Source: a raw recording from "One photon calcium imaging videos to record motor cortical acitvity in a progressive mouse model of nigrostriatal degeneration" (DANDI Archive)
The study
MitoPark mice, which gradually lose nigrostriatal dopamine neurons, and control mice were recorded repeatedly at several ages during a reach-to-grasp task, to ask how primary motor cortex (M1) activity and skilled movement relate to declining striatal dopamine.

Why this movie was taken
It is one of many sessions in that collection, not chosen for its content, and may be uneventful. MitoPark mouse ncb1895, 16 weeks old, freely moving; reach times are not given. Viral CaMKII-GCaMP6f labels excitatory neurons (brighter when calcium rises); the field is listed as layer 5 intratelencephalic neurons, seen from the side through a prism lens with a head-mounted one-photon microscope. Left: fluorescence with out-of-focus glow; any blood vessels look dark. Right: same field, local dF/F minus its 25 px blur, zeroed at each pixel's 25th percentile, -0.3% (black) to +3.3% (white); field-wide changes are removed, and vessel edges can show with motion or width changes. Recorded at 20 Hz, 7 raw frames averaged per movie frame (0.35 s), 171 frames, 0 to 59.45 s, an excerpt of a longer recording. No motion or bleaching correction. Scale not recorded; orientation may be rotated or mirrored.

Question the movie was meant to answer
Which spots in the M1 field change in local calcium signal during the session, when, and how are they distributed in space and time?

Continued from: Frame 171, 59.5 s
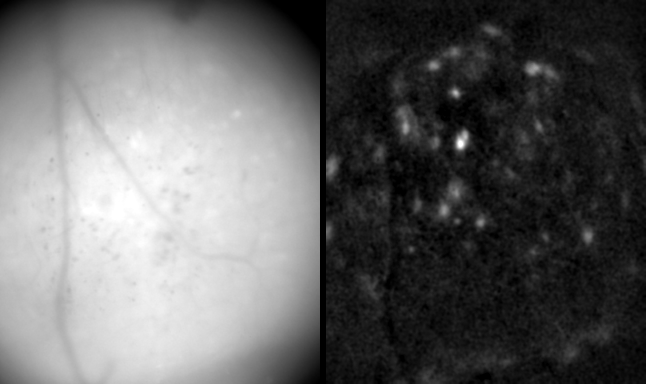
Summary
Excitatory M1 neurons, listed as layer 5 intratelencephalic cells, carry calcium-driven spiking signals that reach other cortex and striatum. Over the minute, activity passed among small, changing sets of compact cells: typically about fifteen spots were active at once (6 to 25), including sixteen at 0.0 s. Strong bursts came from a touching pair beside the branching vessel (17.5 and 21.7–23.1 s), a teardrop-shaped cell (29.7–32.5 s), a touching pair on the probable pial side (46.2–48.6 s) and a tapered cell (54.9–58.8 s). Many bursts outlasted a single GCaMP6f transient, so these cells probably kept firing as their signals slowly declined. The clearest grouped recruitment, at 33.9–34.6 s, had about twice the onsets expected from independent timing, which suggests shared input. Thin processes rising from several somata are probably apical dendrites, which fits pyramidal cells and places the pia toward the vessel-junction end. The effect of dopamine loss cannot be judged from this single session without controls.

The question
The movie answers this partly. Compact, soma-like spots change clearly, each with its own timing: 0.0, 15.7, 32.2, 44.1 and 59.5 s share at most four active spots between any two, and the pattern's similarity to itself falls by about half within 3 s and to near zero by 14 s. Active spots are scattered, with nearly half on the probable pial side, most others in the middle, fewer deeper, and recurring activity at the far margin. The deeper tissue glows about as brightly, so illumination alone does not explain this, but focus or labelling could. Onsets are mostly staggered. Grouped recruitment is clearest at 33.9–34.6 s and weaker at 18.5–19.2 and 37.8–38.8 s, whereas the widest active area, near 42.3 s, built up in steps. Broad haze and vessel-side patches are less certain, especially at 43.4–44.8 s, when the tissue moved slightly, and while the vessels were pale (25–30 s) or dark (52–58 s). Cell identity, field-wide changes and any relation to reaching remain unresolved.

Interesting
1. Touching or close cells burst separately (10.1, 23.4–25.2, 47.9 and 59.1 s), perhaps because local inputs or inhibition differ. Confidence is moderate, since one-photon glow mixes neighbours. Two-photon imaging or demixed traces, compared over many bursts, would test it.

2. A probable apical dendrite's signal can vanish before its soma dims: at 57.8 s the process is gone while the soma is almost undimmed, whereas at 16.4 s the process is lost as the soma begins to dim. In mouse visual cortex, calcium signals of layer 5 neurons rise and decay faster in dendrites than in the soma [PMC6974354], so faster clearance could explain it; dendritic input may instead end first, or a weak signal may be lost in background. Confidence is low to moderate. Fast two-photon imaging of soma and dendrite together, with electrical recording, would separate these.

3. Tissue displacement tends to be followed about 0.7 s later by more cells starting to fire, although the displacements are small fractions of a cell's width. The relation is weak (rank correlation 0.27, more than shifted data give) and was not clear at that delay in two control sessions or in this mouse's 20-week session. Body movement might accompany shared recruitment, but a focus shift could contribute. Confidence is low. Motion correction, synchronized video or accelerometry, and a calcium-insensitive fluorophore would test this; comparing ages and control mice could then ask whether dopamine loss alters it.

